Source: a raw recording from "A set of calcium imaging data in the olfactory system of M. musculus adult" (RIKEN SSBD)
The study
In vivo two-photon calcium imaging (Olympus FV1000) at several levels of the adult mouse olfactory system, comparing activity during nasal airflow and during odors at several dilutions. The collection includes odor concentration series and blank trials.

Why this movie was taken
It is one trial of an acetophenone/guaiacol concentration series in a tracheotomized mouse under artificial sniffing (one cycle per 0.6 s, inferred). The odor is guaiacol 1:900, read from the file label. GCaMP3 reports calcium in olfactory bulb mitral/tufted cells, inferred to be dendrites in glomeruli. Both panels show the same 505 x 24 µm strip, 0.66 µm per pixel. Top: gray fluorescence, fixed contrast, lightly smoothed. Bottom: dF/F against the mean of 48-53 s, 4 µm blur, detector offset not subtracted: black no change, red +30%, yellow +80%, white +150% or more, blue -25%, cyan -50%. Frames are 0.111 s apart, each the mean of 3 scans, covering 48.0-69.8 s of a 73 s recording. Stimulus times are not recorded; onset near 55 s is inferred from other sampled trials' signals. The strip is narrow, and motion and bleaching are uncorrected.

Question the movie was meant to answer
Does mitral/tufted cell calcium change during guaiacol at this dilution and, if so, where, when and in which direction?

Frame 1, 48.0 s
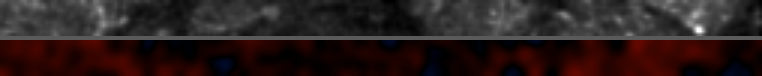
Mitral and tufted cells, the output neurons of the olfactory bulb, are at rest with respect to odor here, probably with ongoing airflow-driven activity. Each cell typically sends an apical dendrite into one glomerulus, where axons of sensory neurons sharing one receptor type release glutamate onto it, while periglomerular and other local interneurons restrain it. Calcium enters the dendrites with depolarization and spiking, and GCaMP3 reports that entry with a lag, so it shows falls only where there is resting activity to lose.

The strip crosses several patches of textured, brighter neuropil, probably slices through separate glomeruli, divided by dim gaps. One very bright spot may be a cell body or a thick dendrite.

Because the mouse is tracheotomized, artificial sniffing sets nasal flow independently of breathing. The trial asks whether guaiacol at 1:900 excites some glomeruli, suppresses others or leaves them unchanged.

Calcium is now slightly above the baseline mean, by less than about 30%, across much of the brighter neuropil, and near the mean in most gaps. That breadth could reflect one phase of the sniff cycle, since airflow alone can drive sensory neurons, but early bleaching or tissue movement could do the same. Rhythmic recurrence every 0.6 s would favor sniffing.

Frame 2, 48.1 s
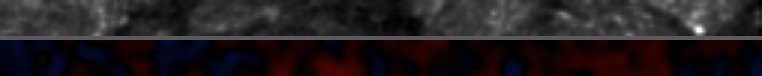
The mitral and tufted cells are still in their pre-odor state, and their airflow-driven calcium is probably falling toward the trough of a sniff cycle; no glomerulus has produced a distinct response. The slight, widespread elevation broke up within one frame: mean calcium at one end of the strip went from about 5% above baseline to about 1% below, while neuropil before the bright spot stayed about 3% above.

A fall of a few percent in 0.11 s is not too fast for GCaMP3, which in beating heart-muscle cells decays in about 0.22 s (PMC4630588). The no-odor trial of this strip shows swings of similar size about every 0.6 s. In acetophenone trials the swing nearly vanishes in the end region when odor suppresses it, while nearby neuropil keeps cycling, which tissue movement would hardly do. Small axial movement may still add to it, but bleaching is too gradual. In this trial one step cannot yet show a rhythm.

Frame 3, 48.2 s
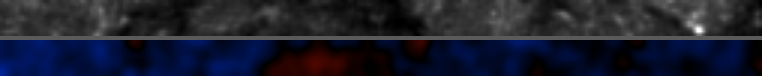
The mitral and tufted cells, still before the inferred odor onset, are probably at the trough between two sniffs, and this drop is not inhibition of particular glomeruli. The weak decline that began at one end now covers most of the neuropil: about 7% below baseline in the end region, 6% in the oval patch and only 2-5% in the rest. The dim central gap stays near baseline, with a weakly raised patch that probably reflects noise where there is little indicator.

Glomeruli tuned to different odorants would fall together if they lost a shared input, such as airflow drive between sniffs. The fall is largest in bright neuropil and nearly absent in the dim central gap, as expected if it comes from dendrites with ongoing activity. A swing of this size over 0.2 s is within GCaMP3's reach, so tissue movement need only be a minor contributor. Recurrence at 0.6 s would confirm the airflow drive.

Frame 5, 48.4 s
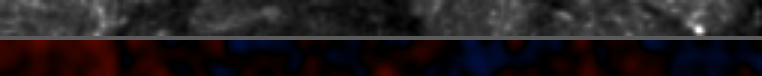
The mitral and tufted cells remain in the pre-odor state, and airflow drive is probably returning with the next sniff. The low signal persisted at 48.3 s, then lifted within one frame: the neuropil at the end that fell first went from about 4% below to 4% above its baseline mean, while most other neuropil is a weak mixture around the mean. The patch near the middle that had stayed high has lost its distinct elevation.

The raised region stops close to the bright dendritic texture edging that neuropil, so it may be one glomerulus, whose cells share a receptor-specific input and are depolarized together by airflow. Going from high to low and back in about 0.4 s fits within one 0.6 s cycle if the first frame caught the end of a high phase. Its apparent lead over the rest of the strip is within one frame and partly reflects its larger swing.

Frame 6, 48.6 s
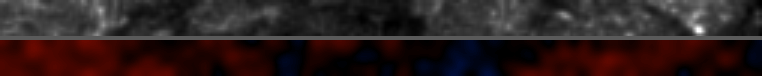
The mitral and tufted cells, still before the inferred odor onset, are probably entering another airflow-driven phase. Neuropil toward the bright spot rose from around its baseline mean to about 5% above it within one frame, joining the end region, now about 8% up, and the oval, about 4% up. The dim central gap is mixed, and neuropil just beyond it remains about 1% low, so the rise is not uniform.

Broad elevation has returned about 0.56 s after the first frame, close to the inferred 0.6 s sniff cycle, and the fall and rise between them fit one cycle. The end region's slightly earlier rise could mean its glomerulus receives airflow drive sooner, though its larger swing also makes its rise visible first. One recurrence does not yet establish a rhythm in this trial, but the no-odor trial of the same strip cycles at the same period.

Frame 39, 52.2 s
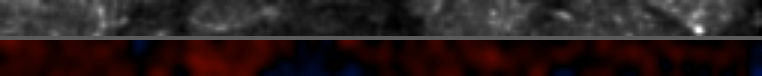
Mitral and tufted cells still show no sustained change before the inferred odor onset, six sniff cycles later. Instead their neuropil has kept swinging at about 0.6 s per cycle, by roughly 7-8% each way in the end region and 4-5% in the oval, before the bright spot and around it. In this last cycle much of it is below its baseline mean at 51.9 s, near it at 52.0 s and above it by 52.1 s. The oval patch, probably one glomerulus, is now the most raised, at about +7%, but it was about 6% low 0.3 s earlier, so this is not a lasting activation.

The rhythm fits airflow depolarizing these cells through sensory neurons, whose activity is known to lock to the nasal cycle in mice (PMC7378796). The same period in the no-odor and acetophenone trials points to a machine-set cycle, not the mouse's own breathing. The dim central gap barely takes part, which argues against tissue movement as the main cause. Territories are nearly in step; neuropil around the bright spot lags the opposite end by only about 0.03 s on average, although it fell later in this cycle. Any guaiacol response must outlast or exceed this cycle.

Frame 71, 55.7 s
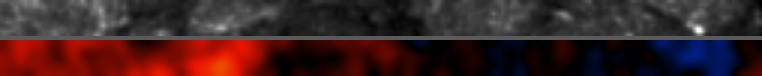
Mitral and tufted cells of the end region and the oval patch are probably giving their first response to guaiacol. The end region skipped its expected airflow peak near 55.1 s and sank to about -13% on average, so the odor may first have reduced its drive. Between 55.4 and 55.7 s both presumed glomeruli then rose, the end region to about +16% and the oval to about +27%, with a spot near +44%. That exceeds the earlier cycles, which peaked near +10%, and comes just after the inferred odor onset, as expected if sensory neurons converging there bind guaiacol and add glutamate to the airflow drive. Part of the end region's climb is the sniff cycle itself. In the no-odor trial of this strip the oval also rises, but about 0.6 s later and more slowly, so only its early, steep onset is a candidate guaiacol effect. The dim gap between them also rises, perhaps from out-of-focus dendrites.

Neuropil around the bright spot instead sinks to about 10-15% low in its core from 55.4 s, failing to reach its usual high phase. The no-odor trial shows a similar fall that develops more slowly, so this may not be an odor effect. Persistence over several sniffs is needed to judge these responses.

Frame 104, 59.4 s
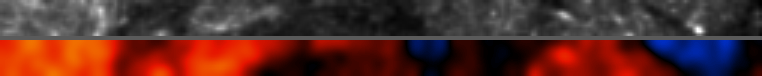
Mitral and tufted cells are now in a sustained odor-period state, some glomeruli excited and one territory low. The end region's excitation grew over the first sniffs, from peaks near +35% at 56.3 s to about +50% by 58 s, and through a whole sniff cycle its GCaMP3 now swings between about +23% and +51%. The no-odor trial shows no rise there, so guaiacol is the likely cause. The oval stays raised, at about +16% to +33%, and its peak trails the end region's by about 0.16 s, whereas before odor the two cycled in step. Guaiacol has therefore probably shifted their timing. The oval's mean rise itself is not specific: the no-odor trial reaches about three quarters of it.

Neuropil just before the bright spot, near baseline at 55.7 s, has joined in gradually, sniff by sniff, to roughly +7% to +19%, more in a dendrite-like structure. The no-odor trial shows a slight fall here instead. Its sensory input may facilitate over sniffs, a pattern known for glutamate input to these cells (PMC8059884), or its cells may have been released from inhibition.

Cells around the bright spot stay about 15-20% low in their core at every phase, with weaker cycling. The fall is therefore not a phase delay, but the no-odor trial reaches the same depth, so it cannot be credited to guaiacol. It may reflect lost airflow drive or a change in flow or carrier air at the valve switch; residual odor is also possible.

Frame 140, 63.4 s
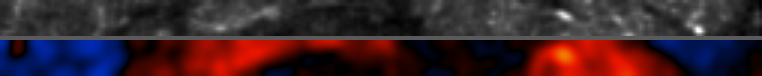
Mitral and tufted cells of the end region lost their excitation abruptly, probably because guaiacol delivery ended near 61.2 s. GCaMP3 there fell from a last peak of about +47% to baseline by 61.7 s and on to roughly 5-15% below it through the latest sniff cycle, except in one small, slightly raised spot at some phases. Acetophenone responses elsewhere in this strip also collapse within about 0.5 s of that moment, which supports a common odor offset. The dip is deeper than in the no-odor trial, near -2% at this stage, so it is probably real. Adapted sensory input or recruited inhibition could cause it; in other work, calcium suppression in these cells nearly always came with reduced glutamate input (PMC8059884), which favors lost drive.

As the end region collapsed, neuropil just before the bright spot strengthened, from about +14% to +30% on average, one dendrite-like structure peaking near +75%. The oval peaked around 61.8 s and still cycles between about +21% and +35%, whereas in the no-odor trial it has fallen to nearly baseline by now. These responses therefore outlast the presumed odor pulse, through lingering odorant, slow sensory offset or release from inhibition. Cells around the bright spot have partly recovered, their core now about 2-13% low.

Cycling persists, so airflow probably continues. Bleaching or a tilted depth shift would hardly reverse the end region while sparing the nearby oval.

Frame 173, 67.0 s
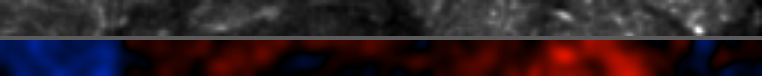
Mitral and tufted cells are returning toward rest at different rates, several seconds after the end region's collapse suggested that guaiacol delivery had stopped. In the oval, GCaMP3 has fallen to roughly +1% to +13% over a sniff cycle, its excitation nearly spent. Neuropil just before the bright spot still holds about +12% to +28%, with its dendrite-like structure highest. This has lasted far longer than GCaMP3's decay and is absent from the no-odor trial, so those cells are probably still being driven, perhaps by odorant lingering in the mucus or by recurrent excitation within the glomerulus. Glutamate input that declines slowly after odor offset is known in other work (PMC8059884).

Cells around the bright spot have largely recovered, reaching baseline at the high phase and dipping to about 9% low in their core at the trough.

The end region stays about 4-14% low throughout, and its small raised spot is gone. Its mean dip no longer clearly exceeds slow drift: the no-odor trial is also drifting several percent low here. Adapted sensory input or lasting inhibition may add to that drift. Weak cycling across the strip suggests that airflow continues.

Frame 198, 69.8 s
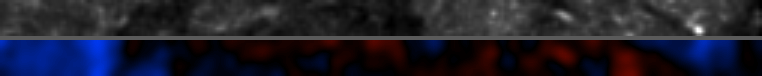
Mitral and tufted cells are back in an airflow-dominated state, with the oval's excitation over and the end region still somewhat low. Over one roughly 0.6 s cycle, GCaMP3 in the oval swings from about 7% below baseline to 6% above, so it again oscillates around rest. Neuropil before the bright spot keeps a weak excitation, about +10% at the high phase but near baseline at the trough, so its drive is probably almost spent.

The end region stays low, by about 5% at its peak and 15% at its trough. Most of that offset also appears by this time in the no-odor trial, so slow drift or bleaching may explain much of it. Its cycling is smaller than before odor, about 4-5% against 7-8% each way, which suggests a reduced airflow response rather than silencing. The oval now trails it by only about 0.04 s on average, so the odor-period timing difference has largely closed.

Cells around the bright spot are again cycling close to baseline, a few percent low on average. In this trial guaiacol probably produced glomerulus-specific excitation; the no-odor trial supports that for the end region and the neuropil before the bright spot, but not for the bright-spot decrease.

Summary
Mitral and tufted cells receive sensory input in glomeruli, shaped by local interneurons; GCaMP3 reports their calcium. Before odor (48.0-55.0 s) the strip swung by 4-8% around baseline every 0.6 s, nearly in step. The same period appears in the no-odor and acetophenone trials, and the swing nearly vanishes where acetophenone suppresses a region, so it is mainly airflow-driven activity, not movement. At 55.4-55.7 s the oval and end region rose, and the core of the bright-spot territory fell 10-15%. The end region built up over several sniffs to peaks near +50%, and neuropil before the bright spot joined gradually. Near 61.2 s the end region collapsed within about 0.5 s and then sat about 12% low, while neuropil before the bright spot strengthened to about +30%, one dendrite-like structure peaking near +75%. The oval peaked near 61.8 s, then declined to near rest by about 68 s. At 69.8 s only weak excitation remained before the bright spot; the end region was still about 10% low on average.

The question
Yes, for some glomeruli. The blank trial of the same strip separates the responses. The end region's excitation (about +38% mean at 57-61 s, against +2% in the blank) and the slow rise before the bright spot (+12% then +30%, against -5% then +2%) are probably guaiacol responses. The oval is ambiguous: the blank also raises it (+19% against +26%), but about 0.6 s later and without the persistence after 62 s. The decrease around the bright spot reaches the same depth in the blank (about -16 to -17% in its core), so it cannot be credited to guaiacol. The glomerulus-like patch between the dim central gap and the late-joining neuropil showed no clear guaiacol response although acetophenone excites it strongly, so the recruitment is selective. The end region's low level after odor exceeds the blank at first (-12% against -2%) but not clearly by the end (-10% against -7%). Stimulus times are inferred, with offset near 61.2 s suggested by the end region and by acetophenone responses. One blank and one guaiacol trial at one dilution cannot give reliability or concentration dependence.

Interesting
1. The end region's cells went from excitation to a dip below baseline at presumed odor offset, just as neuropil before the bright spot strengthened. Adapted sensory input, recruited inhibition and release from inhibition are all possible. In other work suppressed calcium in these cells usually came with reduced glutamate input (PMC8059884). The reversal is certain, its cause is not. Imaging glutamate there, with and without GABA receptor block, would separate these.

2. Guaiacol seems to shift sniff timing. The oval cycled in step with the end region before odor and throughout the blank, but trailed it by about 0.16 s during guaiacol and by only 0.04 s at the end. Such a shift could carry odor information. My confidence is moderate: the lag is one or two frames, and slow indicator decay can distort phase. Faster imaging with recorded airflow would test it.

3. The oval rises and the bright-spot territory falls without nominal odor. Residual odor in the line or a change in flow or carrier air at valve switching could do this. Repeated blanks with a clean line and with valve switching disabled would tell which, and would show how much of the oval's response is really guaiacol.

